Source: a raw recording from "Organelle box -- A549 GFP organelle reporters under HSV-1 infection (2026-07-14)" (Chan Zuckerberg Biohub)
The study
Live A549 human lung adenocarcinoma cells, each well carrying one GFP-tagged organelle marker, are left uninfected or given mCherry-tagged herpes simplex virus 1 (HSV-1) at MOI 3 and imaged on a spinning-disk confocal every 3 h.

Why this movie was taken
It is one of 32 infected fields (wells C5, D5) filmed with this marker; 18 uninfected fields (wells A5, B5) are the controls. It was not chosen for what it shows and may be uneventful. Four panels show one field: top left, GFP-tagged PNPLA2, a marker for lipid droplets (maximum projection, which may not span the cells' whole depth); top right, label-free phase; bottom left, the virus's mCherry, which fills infected cells; bottom right, Hoechst (DNA). The last three are single planes. There are 6 frames, at 0, 3, 6, 9, 12 and 15 h after virus was added; 0.351 µm per pixel. Cells can move, divide or detach unseen between frames. Fluorescence has fixed contrast with gamma 0.7, and the brightest parts can saturate; bleaching, drift and focus are not corrected. Fields of one well may overlap.

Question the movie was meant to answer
Do the PNPLA2-GFP signal, cell shape, nuclei and viral mCherry signal change over 15 h after HSV-1 is added, and if so when and in which cells?

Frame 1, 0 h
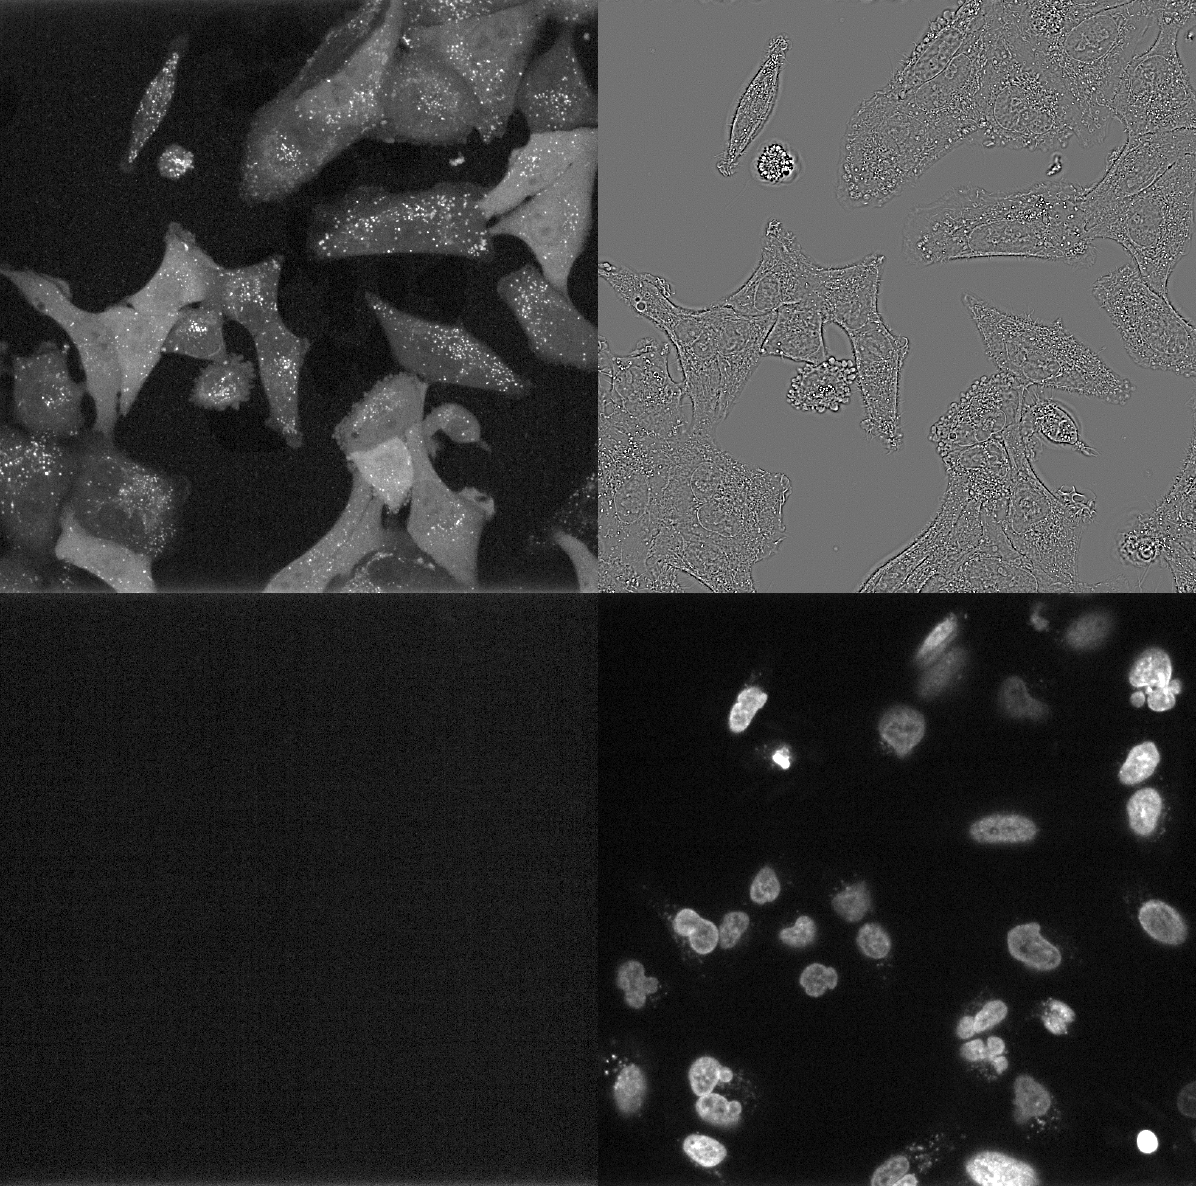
A549 cells store neutral lipid in droplets, and PNPLA2 (ATGL) works at the droplet surface, taking the first fatty acid off triacylglycerol to supply fuel, membrane synthesis and signalling. The tagged lipase shows two pools here: puncta, probably droplet-bound enzyme, and a diffuse pool through the cell body. Their balance varies: some spread cells carry dozens of puncta over a dim background, while neighbours are diffusely bright with few, perhaps reflecting differences in expression or lipid load.

HSV-1 is known to fuse with the cell, send its capsid along microtubules to a nuclear pore and release its DNA into the nucleus, where genes are expressed in immediate-early, early and late waves. The mCherry reporter needs that expression, so it marks productive infection rather than entry. At MOI 3 most cells should receive virus, but not equally. The experiment asks whether the lipase pools, cell shape and nuclei then change.

No cell shows mCherry yet, as expected before reporter expression. Most cells are spread and attached, but the culture is not pristine: several nuclei are lobed or fragmented, a few cells are rounded or blebbed, and one small round cell has compact, bright DNA, probably dying. These defects predate any plausible viral effect and form the baseline.

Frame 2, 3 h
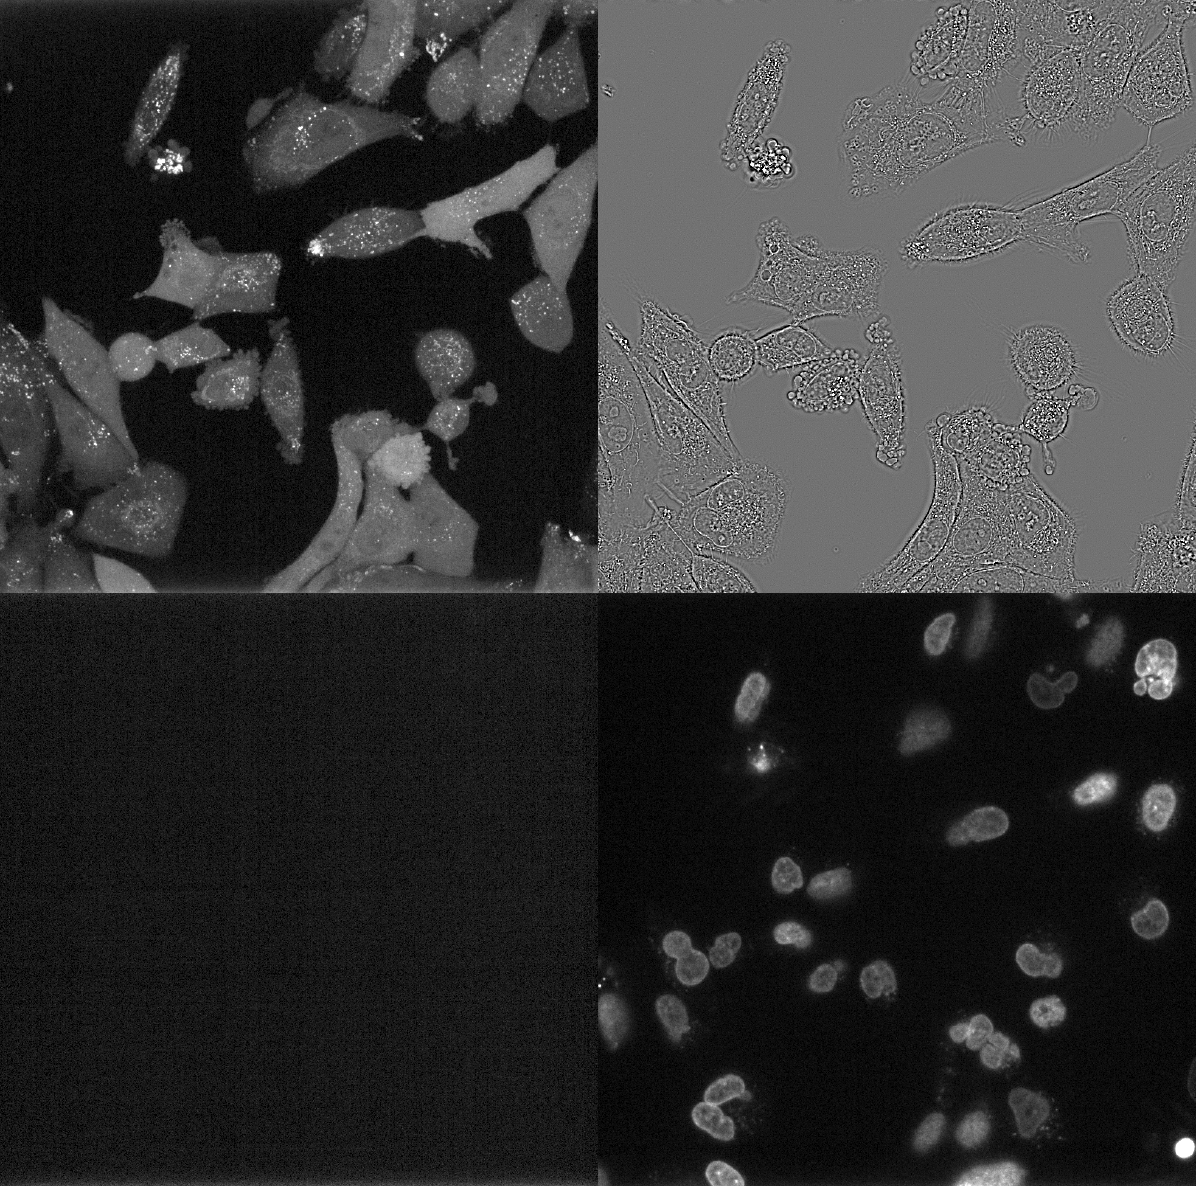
Several cells are pulling in their edges and losing spread area while still showing no mCherry. The long, droplet-rich cell has narrowed to a spindle with its brightest PNPLA2 puncta packed at one tip. The diamond-shaped cell below it appears to have rounded up, leaving fine retraction fibres on the substrate. Its nucleus is lobed but uncondensed, so this is probably not mitotic rounding. The branched group has separated into compact cells, and blebbing has increased in a few.

Loss of adhesion and increased cortical contractility would explain this. Cells now cover about 40% of the field, down from 47%, whereas three uninfected fields spread over the same interval, from 47–51% to 54–56%, so ordinary motility is an unlikely cause. In corneal cells the immediate-early protein ICP4 activates Rap1b and rearranges the cytoskeleton, measured from about 6 h (PMC10385634), so an early viral effect is plausible; stress from the inoculum remains possible, and one of two other infected fields barely contracts by 3 h. Puncta persist, but contraction crowds them and thickens the cells, so brighter patches need not mean more lipase or lipid. Nuclei mostly stay intact. The already dying cell has more scattered, bright PNPLA2 clumps; its DNA looks dimmer in this single plane, but Hoechst is weaker across the field and focus could explain it.

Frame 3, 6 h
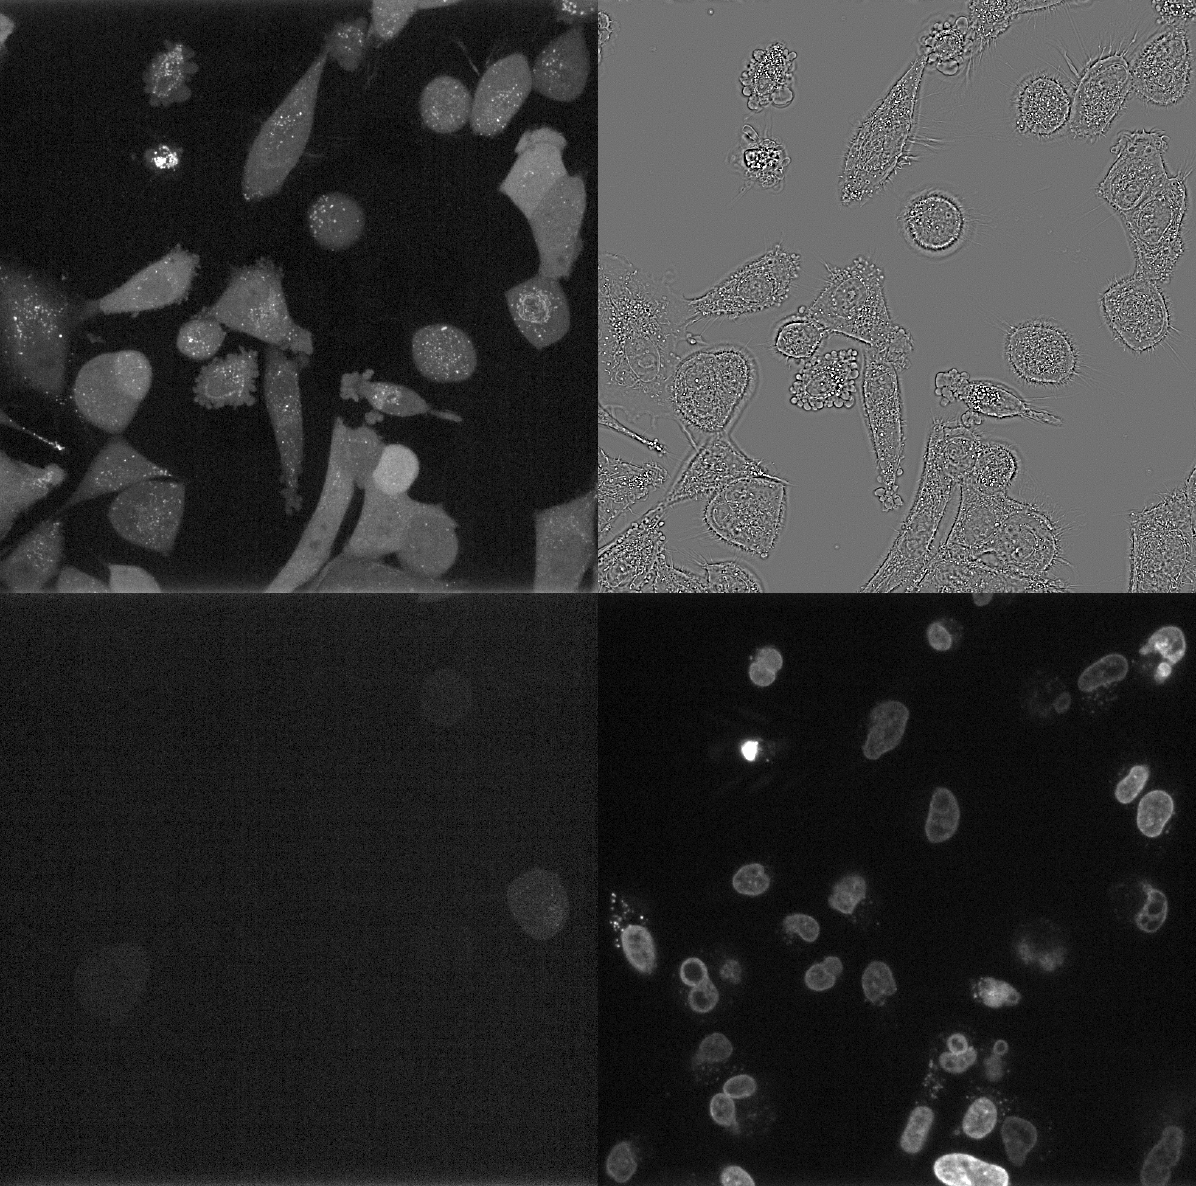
Productive infection has become detectable: three cells, plus one cut off by the field's edge, now contain faint, cell-filling mCherry, so viral genes have been expressed there for long enough for the reporter to accumulate. The three are compact rather than spread. One signal fills the formerly elongated cell and perhaps the round neighbour lying over it; the elongated cell's nuclear lobes, evenly stained at 3 h, include one with a Hoechst-poor centre and a bright rim. Another positive cell has similar hollows in its nucleus, PNPLA2 gathered in a punctate ring around it, and a few small mCherry spots. HSV-1 replication compartments push host chromatin to the nuclear edge, from about 4 h in Vero cells and later in B cells (PMC6832731), which would fit. At least two cells without detectable mCherry already have Hoechst-poor centres, so the nucleus may begin to change before the reporter shows, though a single plane through lobed nuclei could mislead.

Contraction is wider than mCherry, and cells now cover only about 31% of the field. The droplet-rich spindle has apparently rounded, its tip cluster replaced by puncta along one side, yet it has no detectable reporter. Such cells may be infected below detection or stressed. PNPLA2 shows no common response.

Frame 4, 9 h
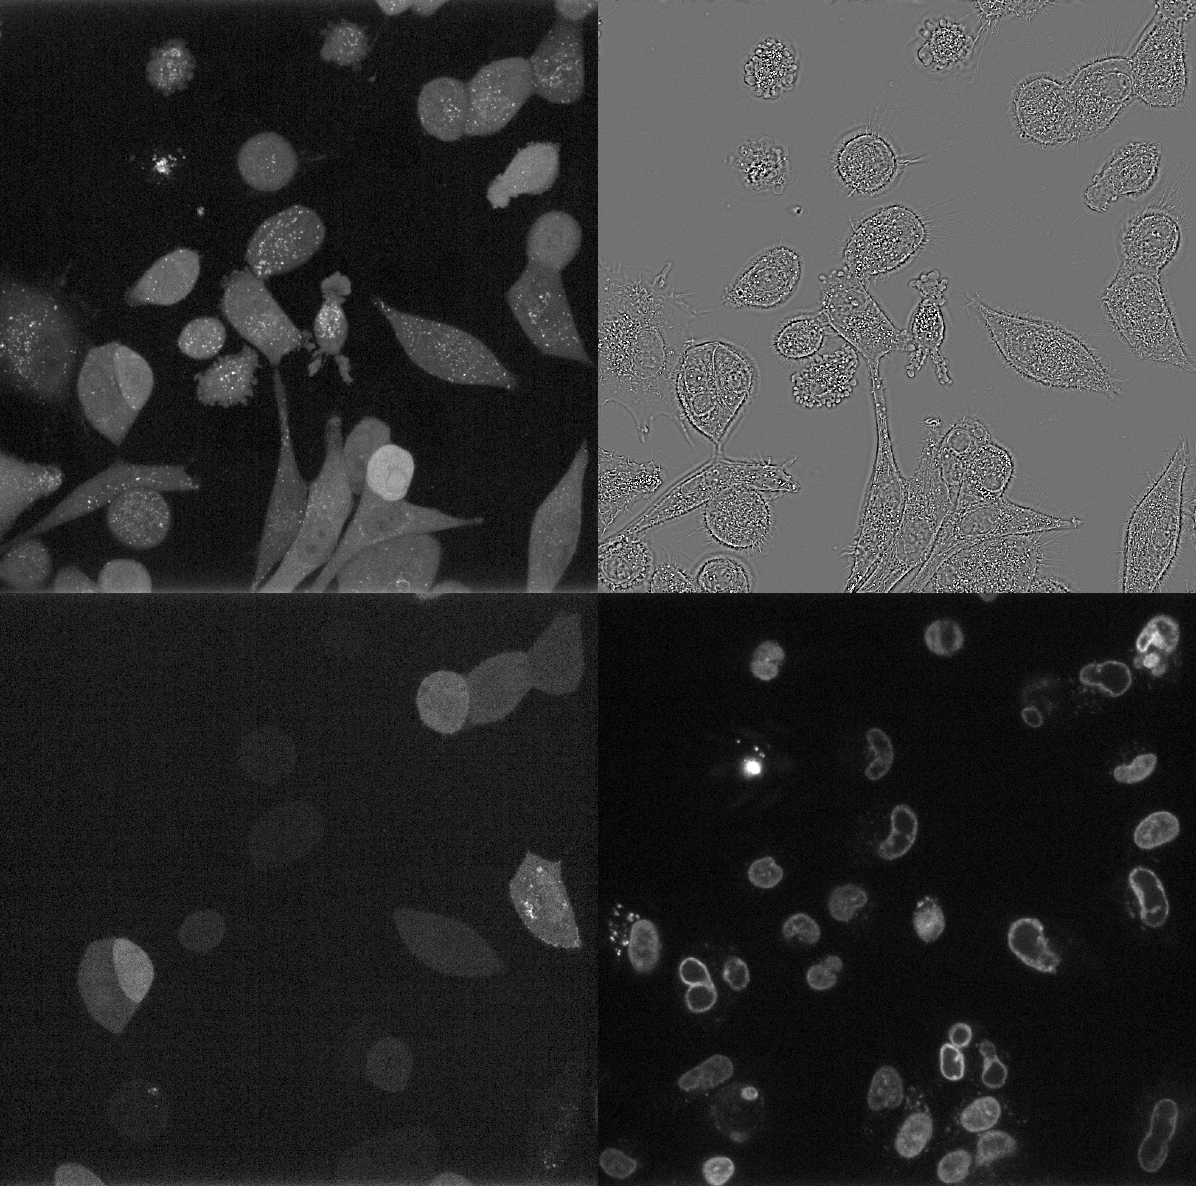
Productive infection has spread to at least sixteen cells, roughly half of those in the field, some only faintly positive, while the early positives have brightened several-fold. Staggered onset probably reflects unequal virus dose or differing speed of gene expression; even at MOI 5, onset in Vero cells varied by more than 3 h (PMC5671993). In many positive cells Hoechst now outlines an emptied nuclear interior: the separate hollows in the former ring-bearing cell have become one large cavity, and several other nuclei have turned into rims. The cell touching the ring-bearer, still without mCherry, keeps an evenly stained nucleus. In other work, growing viral replication compartments displace and compact host chromatin this way (PMC6832731). Such rims are almost absent from uninfected fields, so infection is the likely cause and the 6 h hollows look more likely to be real. One small round positive cell keeps a mostly evenly stained, lobed nucleus.

Contraction can reverse: the former diamond-shaped cell has re-spread into a spindle while becoming positive. The rounded droplet-rich cell, if tracked correctly, is also positive, supporting earlier infection below detection. One blebbing cell is just positive and has a Hoechst-poor band across its nucleus; the other strongly blebbing cells remain negative, so blebbing neither marks nor excludes infection. PNPLA2's nuclear ring has loosened, yet several infected cells retain many puncta, arguing against uniform droplet loss.

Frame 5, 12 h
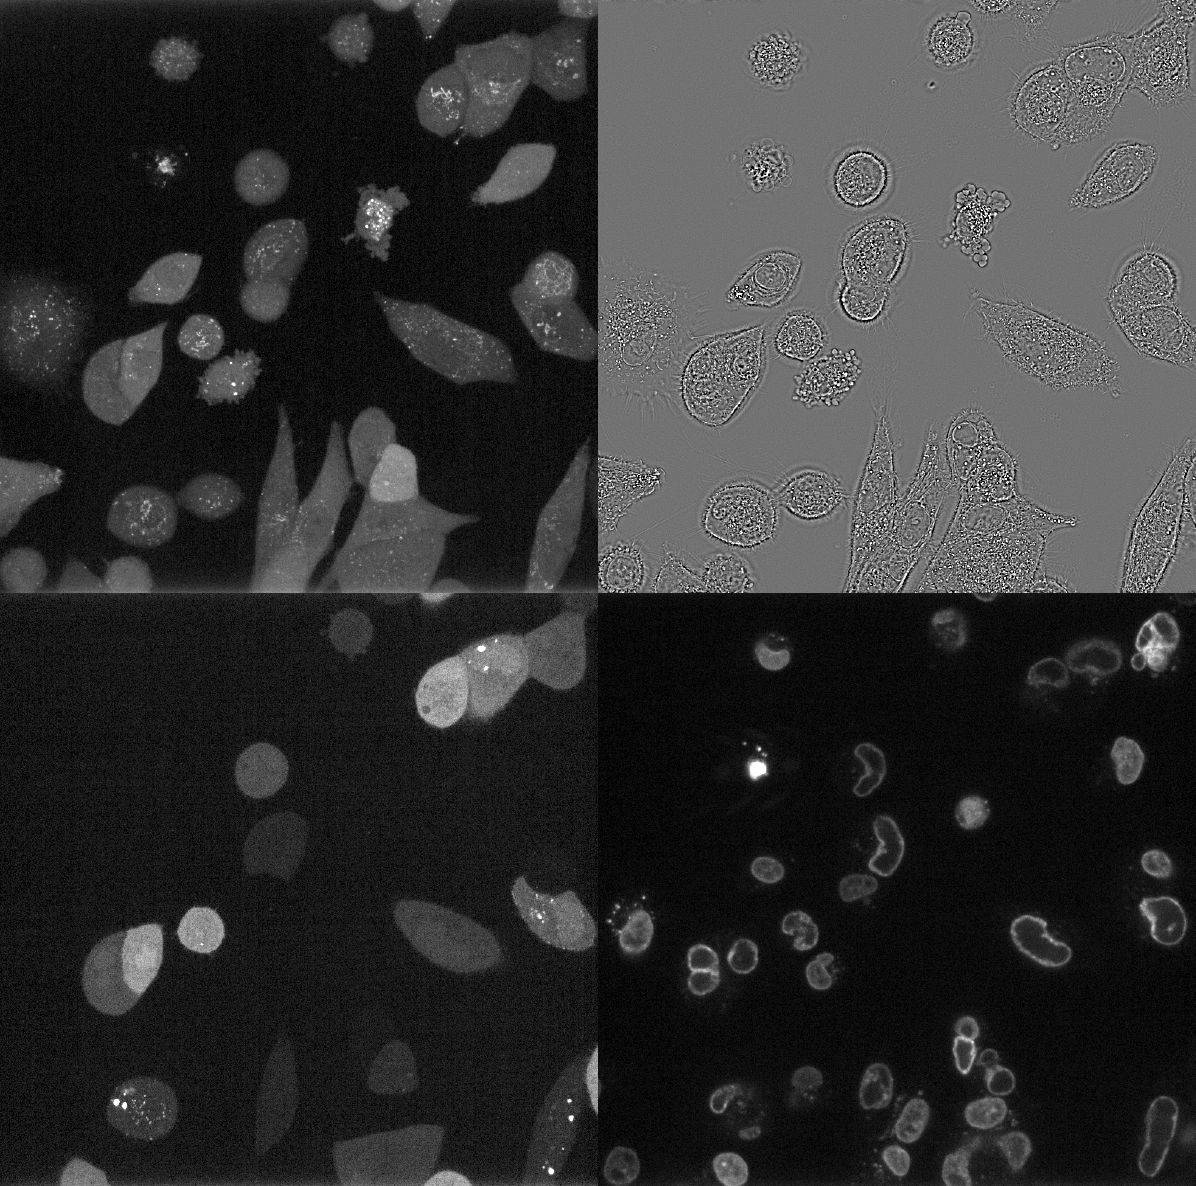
Viral gene expression is strengthening and reaching more cells. The small round cell that kept a mostly even nucleus at 9 h now has bright mCherry, more than ten times its 9 h level, and a hollowed, C-shaped Hoechst outline, fitting later replication-compartment growth. The re-spread spindle's nucleus has become a wider rim-bounded cavity. The faint blebbing cell has brightened about fivefold, confirming that blebbing does not exclude infection; the others remain negative.

PNPLA2 has reorganised: dispersed puncta give way to clusters, short strands or perinuclear meshwork in several positive cells. Droplet clustering, or lipase redistributing onto compacted organelles, could do this. The small round cell overlying a positive neighbour at the field's edge shows the most striking mesh while its own mCherry is only just detectable and its nucleus is not yet emptied, so the mesh can appear early in reporter accumulation. Bright strands and clusters also form in other infected fields of this experiment, whereas uninfected cells show puncta and at most a finer perinuclear network, so the change is probably linked to infection.

Shape still uncouples from mCherry: two elongated, negative cells have apparently rounded with evenly stained nuclei, while the infected spindle stays spread. Bright mCherry spots, now plain in at least four positive cells, may be aggregates or vesicles.

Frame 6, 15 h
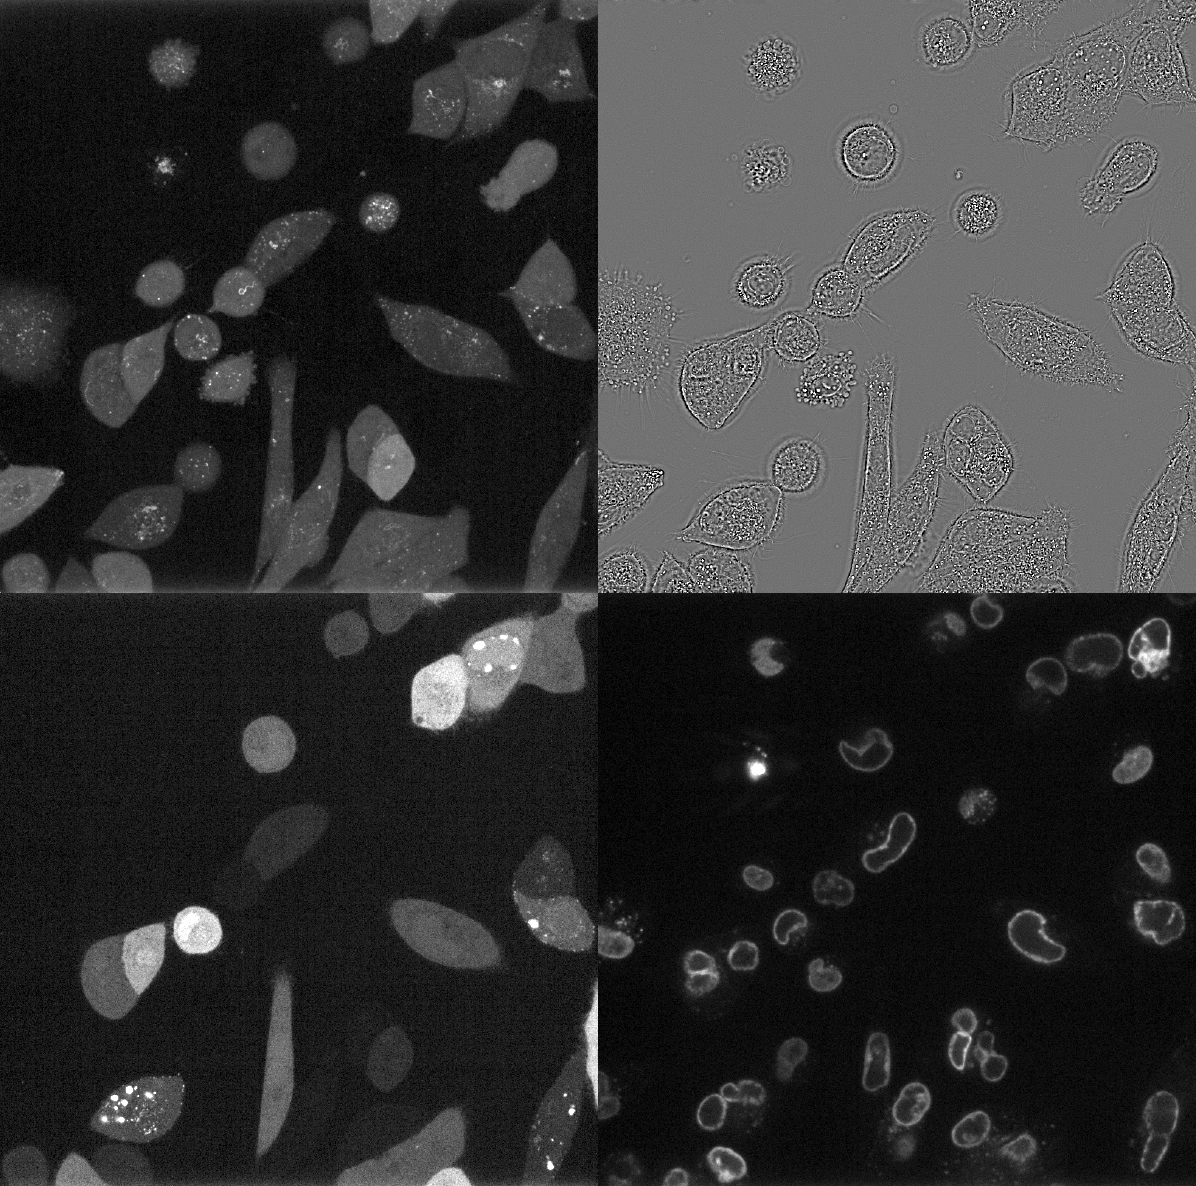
Viral gene expression is still rising and recruiting late cells, with no sign of mass lysis by 15 h. mCherry has strengthened about eightfold in the stretched, narrow cell, and the small cell beside the ovoid one is just positive, its nucleus now carrying several Hoechst-poor hollows. Early replication compartments would fit.

The cell with the PNPLA2 mesh has re-spread, lost most of the mesh and brightened strongly in mCherry, so the mesh was a passing arrangement in a cell whose infection was advancing. Strands and clusters persist in other positives, including the small newly positive cell, whereas the large infected spindle keeps dispersed puncta.

mCherry spots have enlarged or multiplied in at least four cells, in two of them strikingly, mostly over or around the nucleus. These could be aggregates or, if the reporter is fused to a viral protein, sites of viral accumulation.

Several infected cells have re-spread, while two negative cells contracted. The large blebbing cell became compact, still negative, with mottled DNA; it may be dying independently of reporter expression.

